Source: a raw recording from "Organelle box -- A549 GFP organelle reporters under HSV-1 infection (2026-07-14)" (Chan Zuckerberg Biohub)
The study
Live human lung adenocarcinoma A549 cells, each well carrying one GFP-tagged organelle marker, were left uninfected or infected with mCherry-tagged herpes simplex virus 1 (HSV-1) at MOI 3 and imaged on a spinning-disk confocal every 3 h.

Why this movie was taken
It is one of 32 infected fields (wells C2, D2) filmed with this marker, alongside 18 uninfected fields (A2, B2), and was not chosen for what it shows. Top left: GFP, listed as EDC4 (P-bodies); the name is doubtful, as the pattern matches ATG101 (autophagosome formation sites) on other plates, so two lines may have been swapped. Top right: label-free phase, one plane. Bottom left: viral mCherry, which fills infected cells, one plane. Bottom right: Hoechst (DNA), one plane. Seven frames, at 0 to 18 h after virus was added; 0.351 µm per pixel. GFP is a maximum projection that may not span the cells' depth. Fluorescence is shown with gamma 0.7 and fixed contrast; the brightest parts can saturate. Bleaching, drift and focus are uncorrected. Cells can move, divide or detach unseen between frames.

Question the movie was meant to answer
Do the GFP marker's pattern, the cells' shape, the nuclei and the viral signal change over 18 h after virus is added, and if so when and in which cells?

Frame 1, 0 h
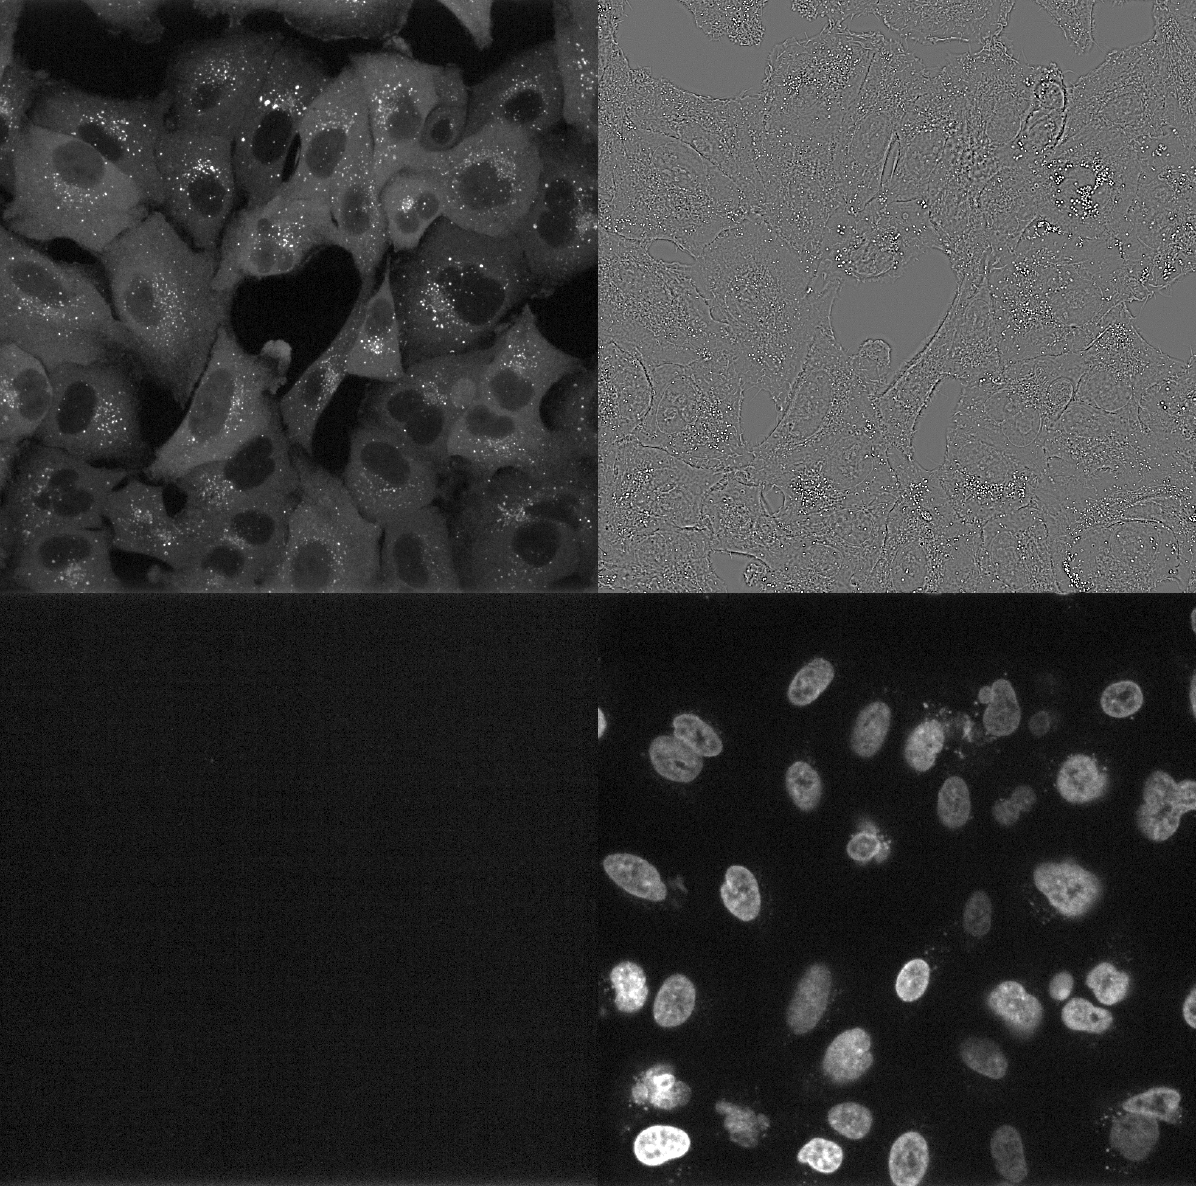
These A549 cells, an alveolar-type lung carcinoma line, form a nearly confluent epithelial sheet, and the experiment asks how HSV-1 remodels them. From other work, the virus fuses with the cell, its capsid travels along microtubules to a nuclear pore, and its DNA is transcribed and replicated in the nucleus, while viral proteins suppress host mRNA and counter autophagy. The GFP marker should report one of those targets: P-bodies, where EDC4 scaffolds mRNA decapping, or sites where ATG101, part of the ULK1 complex, starts autophagosomes.

At 0 h the cells look uninfected: no mCherry rises above background, as expected before viral genes are expressed. The marker is diffuse in the cytoplasm, mostly low in nuclei, and concentrated in many puncta of varied size, often clustered on one side of the nucleus. So many juxtanuclear spots would suit autophagy-related membranes better than the usual few P-bodies, but the pattern cannot settle identity. Expression and puncta number already differ between neighbours, so each cell is its own best baseline.

Cells are spread and flat, with granules around many nuclei. Most nuclei are smooth ovals with textured chromatin; several are lobed, paired or ragged, and a few look fragmented, abnormalities too early to be viral effects.

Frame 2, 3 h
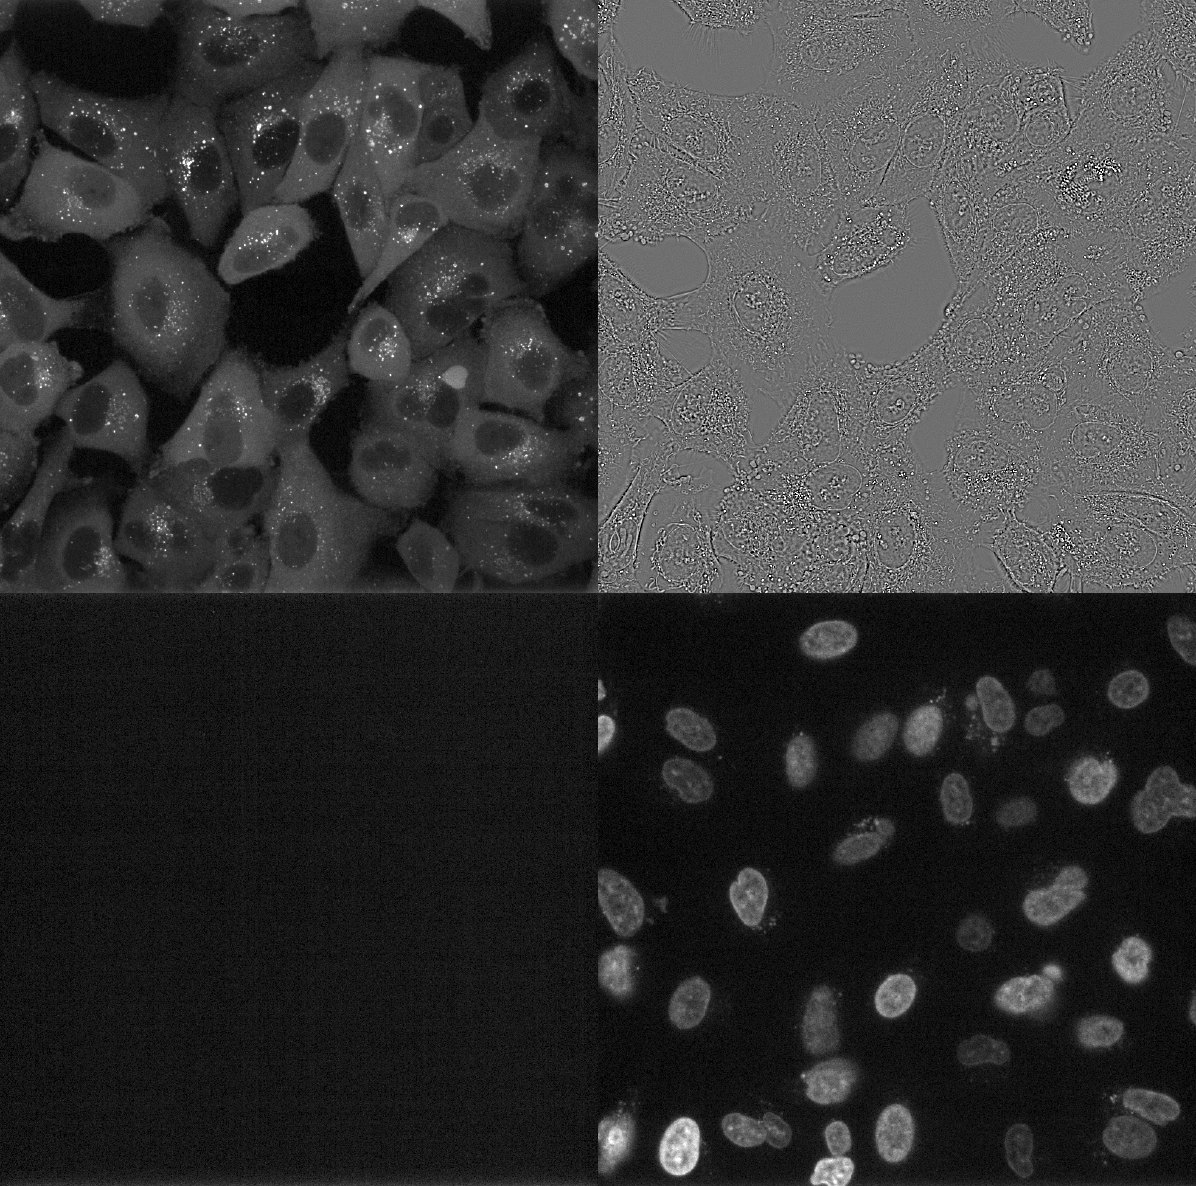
Infection is still silent by every readout here: no cell has mCherry above background at 3 h. This does not mean the virus is still outside. In other work, HSV-1 capsids reach nuclei within an hour or two and immediate-early genes are on by about 3 h, but a reporter can take longer to accumulate and mature.

The sheet is mainly rearranging itself, as motile A549 cells do. A cell bordering the central gap has drawn in to a compact oval, while a rounder neighbour has stretched into a spindle with a trailing process. Gaps persist and no general rounding is visible.

The GFP puncta remain bright and juxtanuclear in most cells, so the marked structures are neither broadly dispersed nor lost. Nuclei keep textured chromatin without obvious replication compartments; their lower Hoechst signal may be bleaching or focus. One apparently paired set of nuclei has moved apart, so these were overlapping neighbours, not one binucleate cell.

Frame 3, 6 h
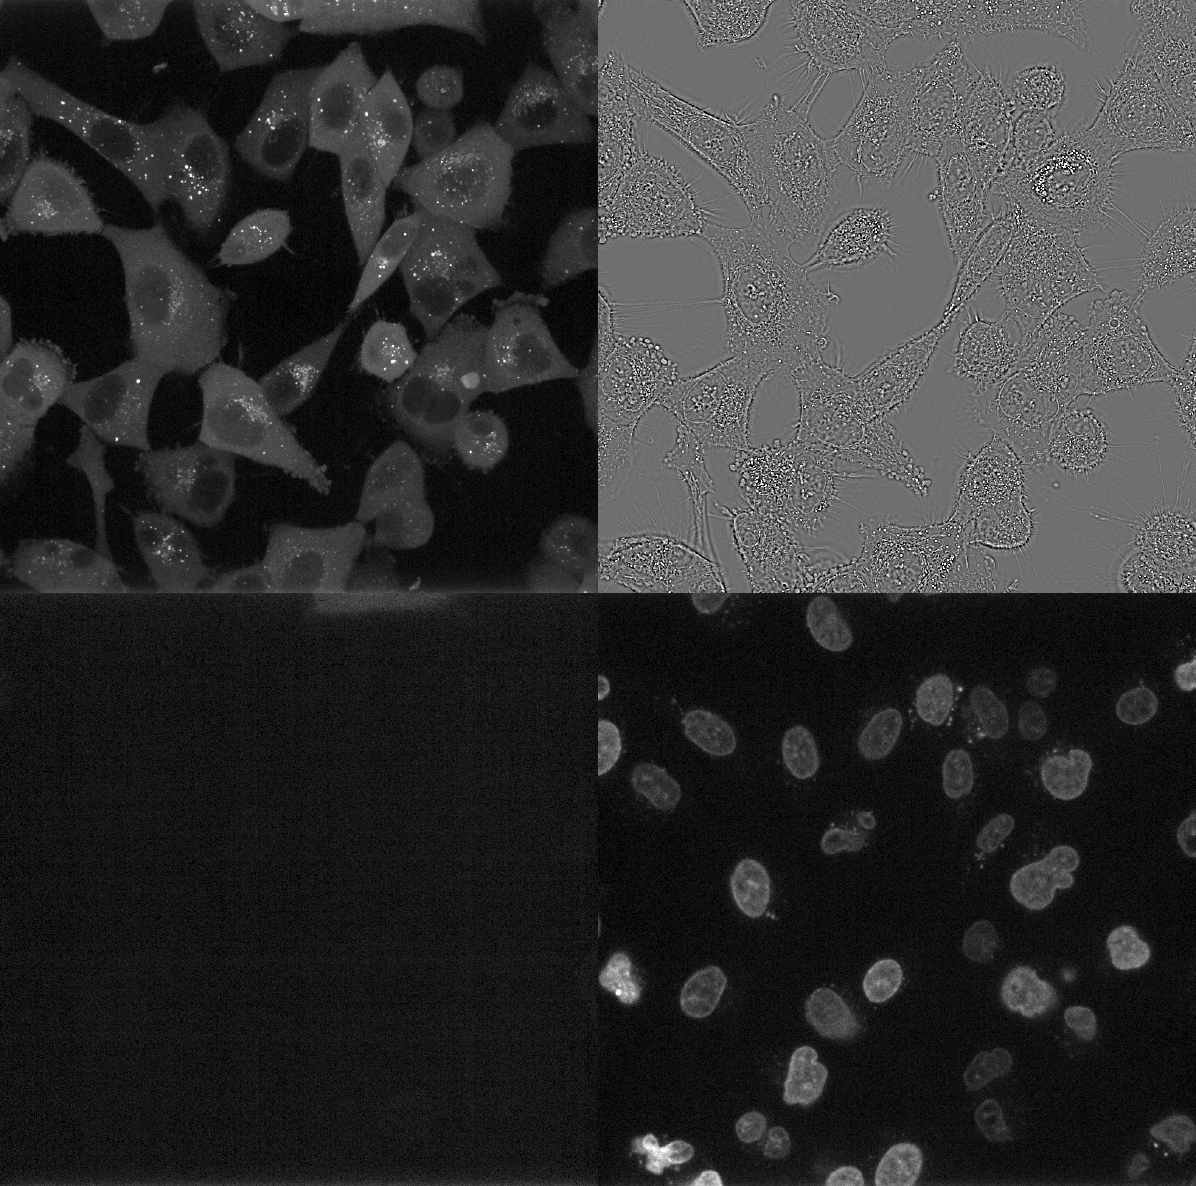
The epithelial sheet is coming apart. Between 3 and 6 h most cells shrink their footprint and lose contact with neighbours, so the area covered falls from about 81% to 55% and thin retraction fibres remain where edges stayed anchored. A spread cell at lower right has become a small sphere, while others taper into spindles. In uninfected fields filmed the same way the cells instead spread and fill their gaps, so handling or light alone does not explain this. It is probably an early cytopathic effect of HSV-1, with actomyosin tension outpacing weakened adhesions.

The first viral mCherry is clear only in a broad cell at the top edge, with bare traces in a lower cell and at the side edges. Most retracting cells still lack it, so shape changes before the reporter becomes detectable, which does not prove those cells are uninfected.

Marker puncta persist beside nuclei, even in the rounded cell. Diffuse GFP holds its level while fewer bright puncta are resolved than at 3 h, perhaps partly because contracted cells crowd them in projection. Several nuclei are more lobed, perhaps from altered cytoskeletal tension. Chromatin is starting to shift outward: the Hoechst edge-to-centre ratio rises above the uninfected range, and one left-edge nucleus, only partly in view, already has a clear rim.

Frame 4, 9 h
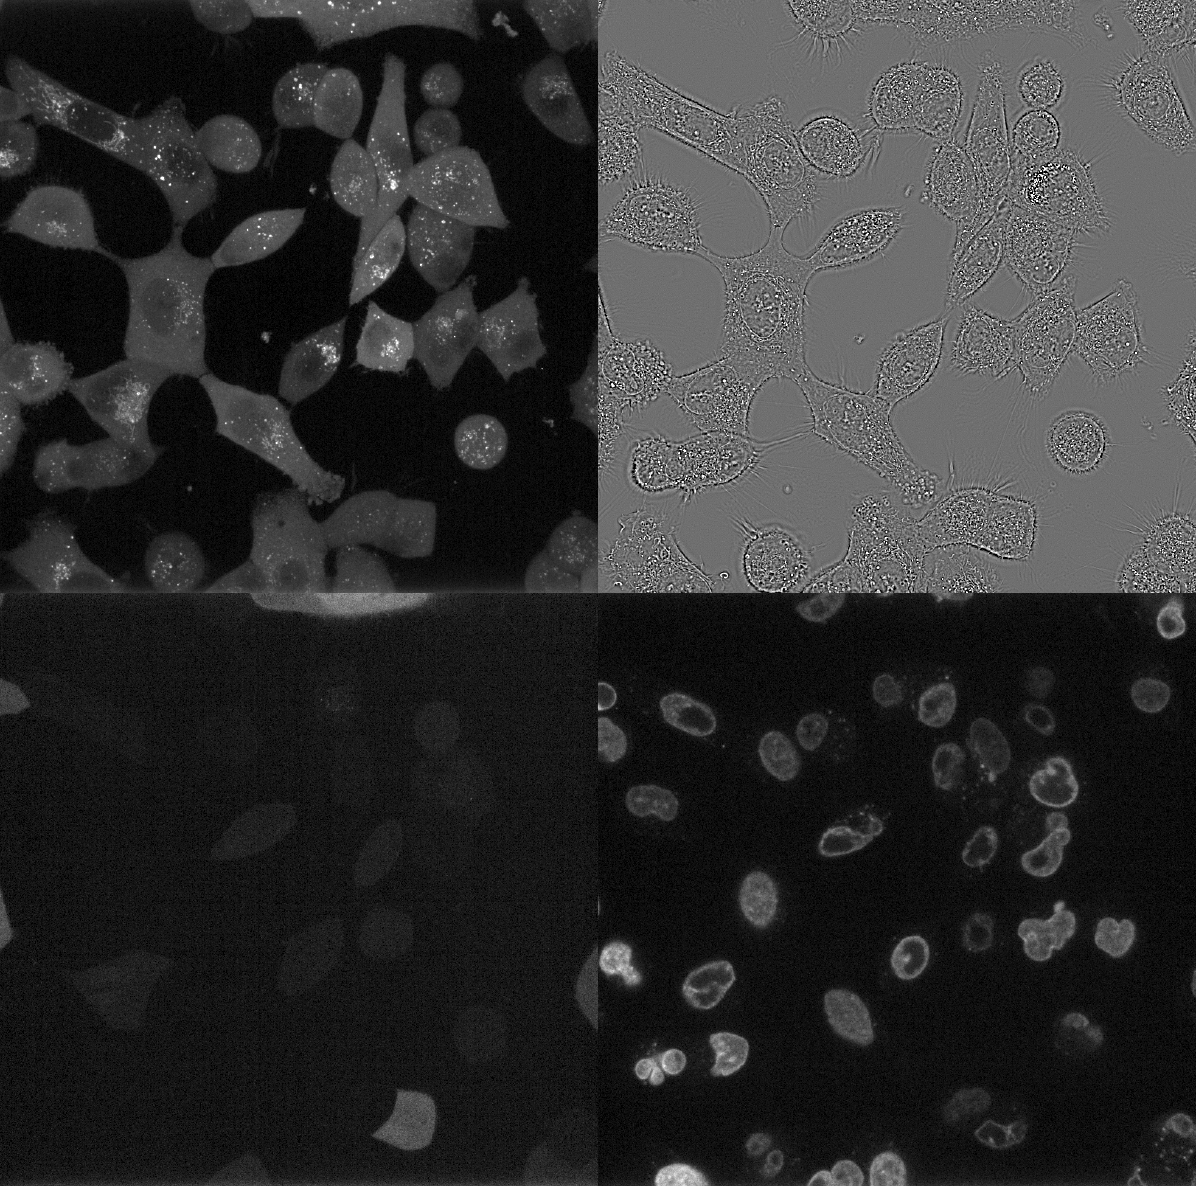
Infection now shows in nuclei as well as shape. Between 6 and 9 h many nuclei, about a third of those measurable, lose their even chromatin texture, leaving Hoechst as a rim around a dim interior, sometimes with a central remnant. No measured nucleus in the uninfected fields reaches this state. It fits viral replication compartments expanding and pushing host chromatin to the envelope, two processes that run together in HSV-1-infected cells (PMC6832731), though viral DNA itself is not labelled here.

Viral mCherry brightens strongly in the top-edge cell, one lower cell and cells cut by the left and right edges, and faintly in several spindles and compact cells. Most of these have rimmed nuclei; the central tethered cell and its elongated neighbour have no clear mCherry and still textured chromatin. Infection is therefore asynchronous, probably reflecting unequal viral dose or entry time.

Retraction continues, isolating cells on thin bridges, with several now spherical. Marker puncta persist, and in a few faintly mCherry-positive cells they gather into denser juxtanuclear clusters. Membrane reorganisation could explain this, but thicker, rounded cells also stack puncta in projection. The strongly positive lower cell has few puncta, but already did at 6 h.

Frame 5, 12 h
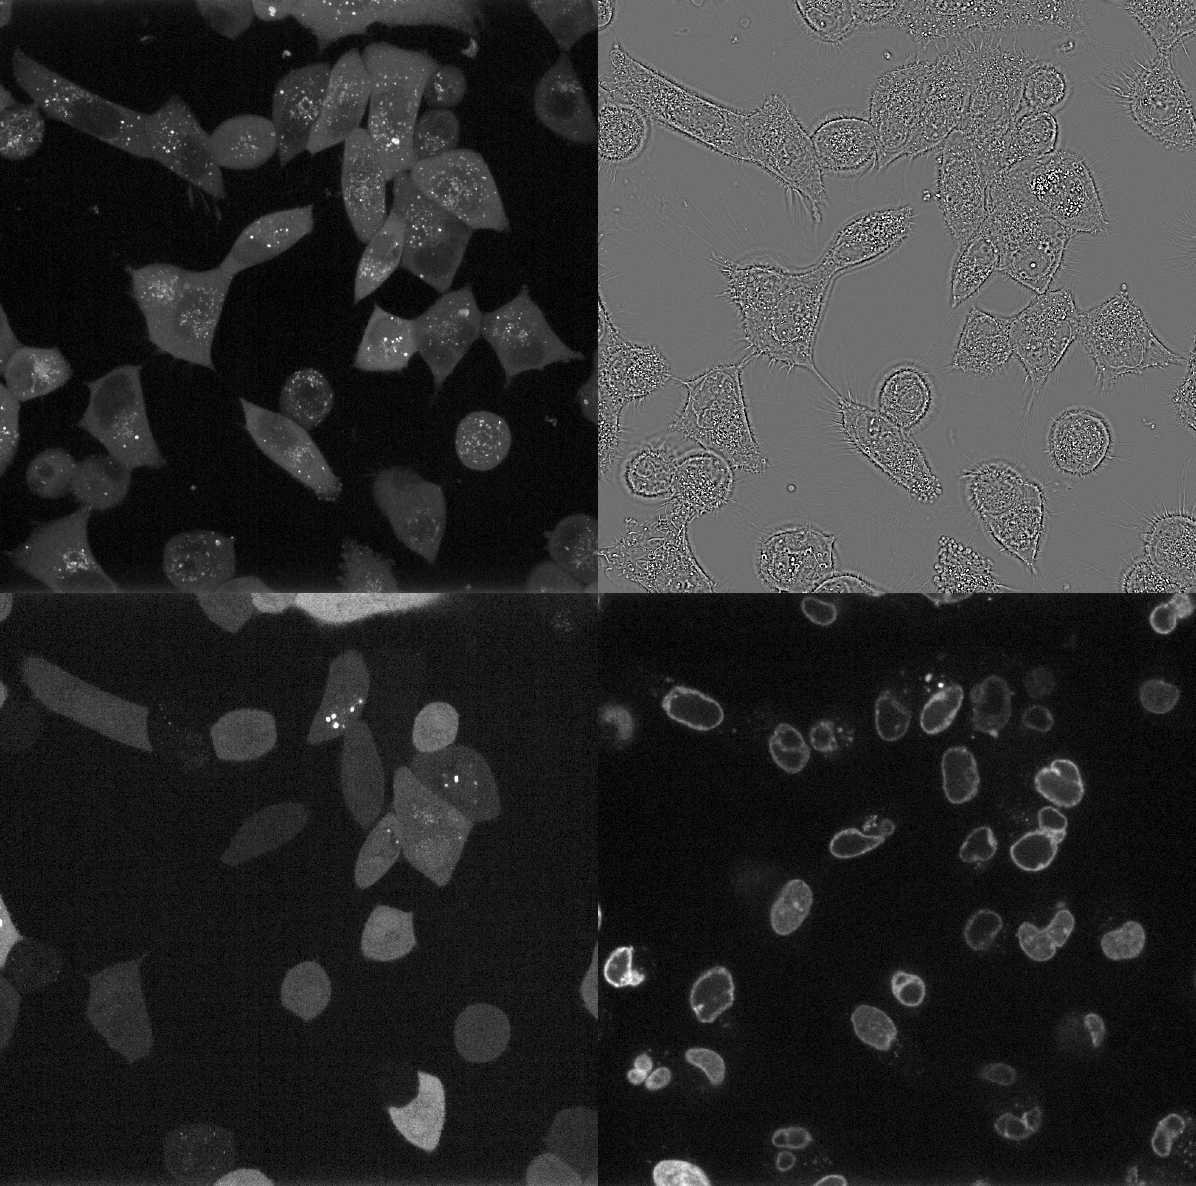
Viral gene expression is now widespread but still uneven. Between 9 and 12 h mCherry rises in most cells of the upper cluster, the long cell at upper left and several rounded cells, some with bright mCherry spots that could be viral protein aggregates or lysosomes. It is only just detectable in the tall upper cell and in the neighbour indenting the bright lower cell. Hoechst in most positive cells is largely reduced to a rim, consistent with replication compartments filling the nucleus. The cell touching the long one has gained a rimmed nucleus too, with only faint mCherry grains over it. The central cell and its lower elongated neighbour remain mCherry-negative, with textured chromatin. Sharp mCherry borders between touching cells argue against fusion there.

GFP puncta disperse in several positive cells: the long cell loses its dense juxtanuclear group, and a spindle that rounded up now has puncta around its nucleus. The clustering noted at 9 h was therefore transient in at least some cells. Microtubule or membrane reorganisation may scatter them, though rounding contributes.

Retraction is not uniform. Upper cells have re-spread against one another, while the central cell has lost some bridges but keeps thin ones to the spindle and the elongated cell. Its tethered left neighbour has apparently been drawn in against it, making a pair.

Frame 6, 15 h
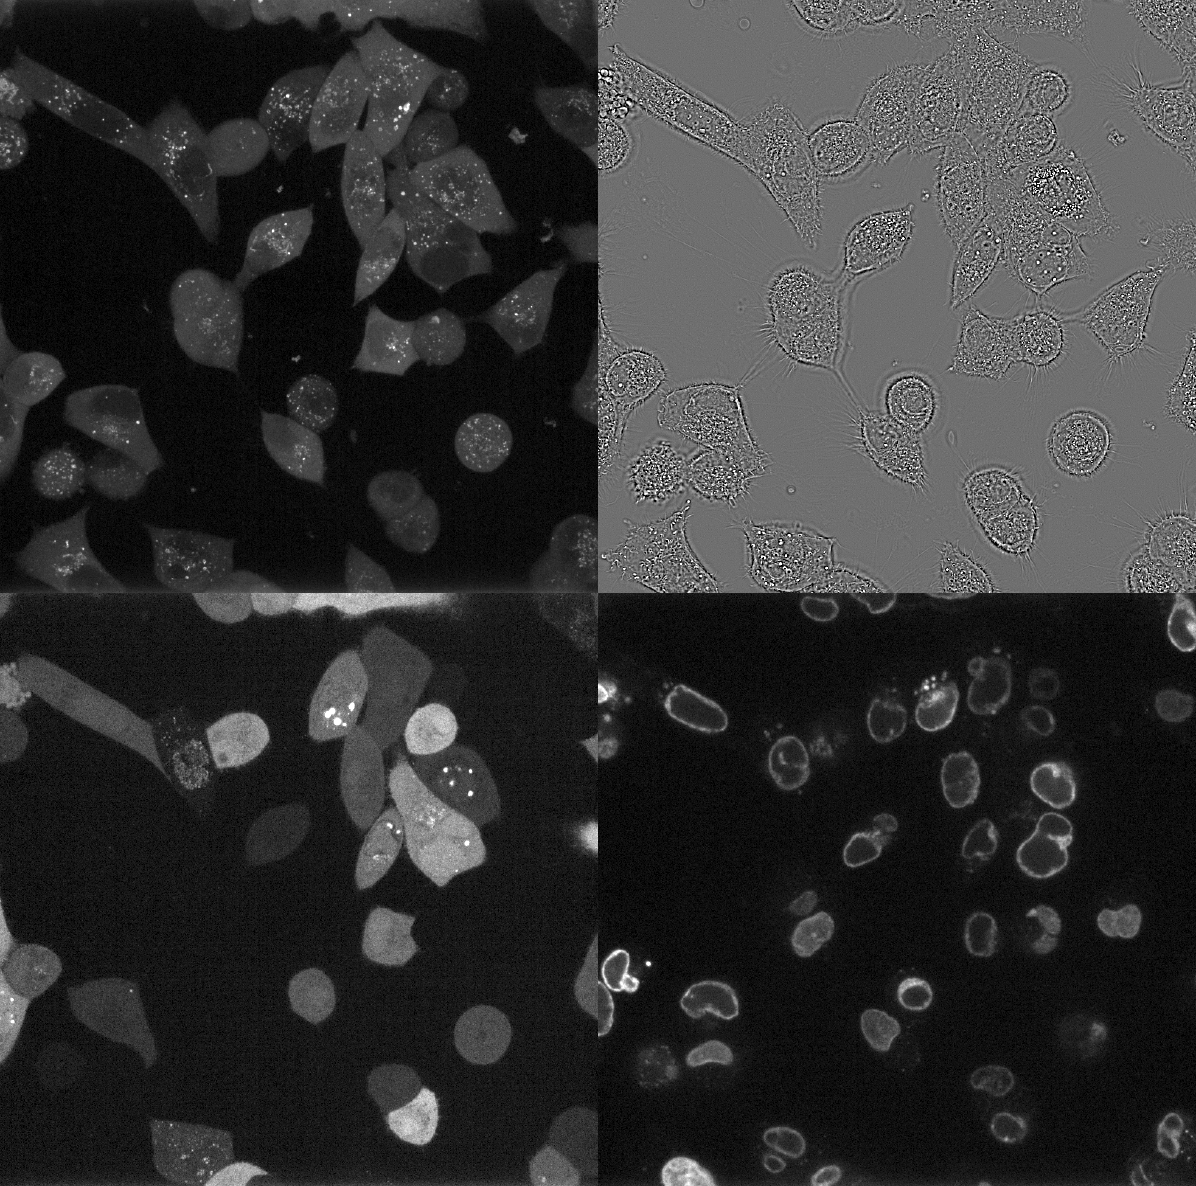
Late viral expression is intensifying, and a few more cells are joining. Between 12 and 15 h mCherry rises strongly in the rounded cell left of the upper cluster and in the cluster's broad lower cell. The tall upper cell and the neighbour indenting the bright lower cell, both barely detectable before, become clearly positive, while a small round cell beside the cluster and a rounded one at lower left turn faintly positive. Delayed primary infection or spread from neighbours could explain these; in HSV-1-infected fibroblasts later waves of onset at 8 and 11 h were attributed to secondary infection (PMC6570482). Spots enlarge in several positive cells, probably aggregates or vesicles. In the cell touching the long one, mCherry grains now fill the area inside the Hoechst rim, with fewer in the cytoplasm and little diffuse signal, so viral protein is probably gathering in the nucleus.

As its mCherry rises, that left rounded cell loses most GFP puncta, though diffuse GFP remains. A positive sphere below keeps many, so dispersal or loss is not obligatory.

The central pair and the elongated cell below contract while still mCherry-negative with textured nuclei, so retraction is not specific to reporter-positive cells. A blebbed, clumped mCherry-positive cell at the left edge, beside bright Hoechst fragments, is probably dying.

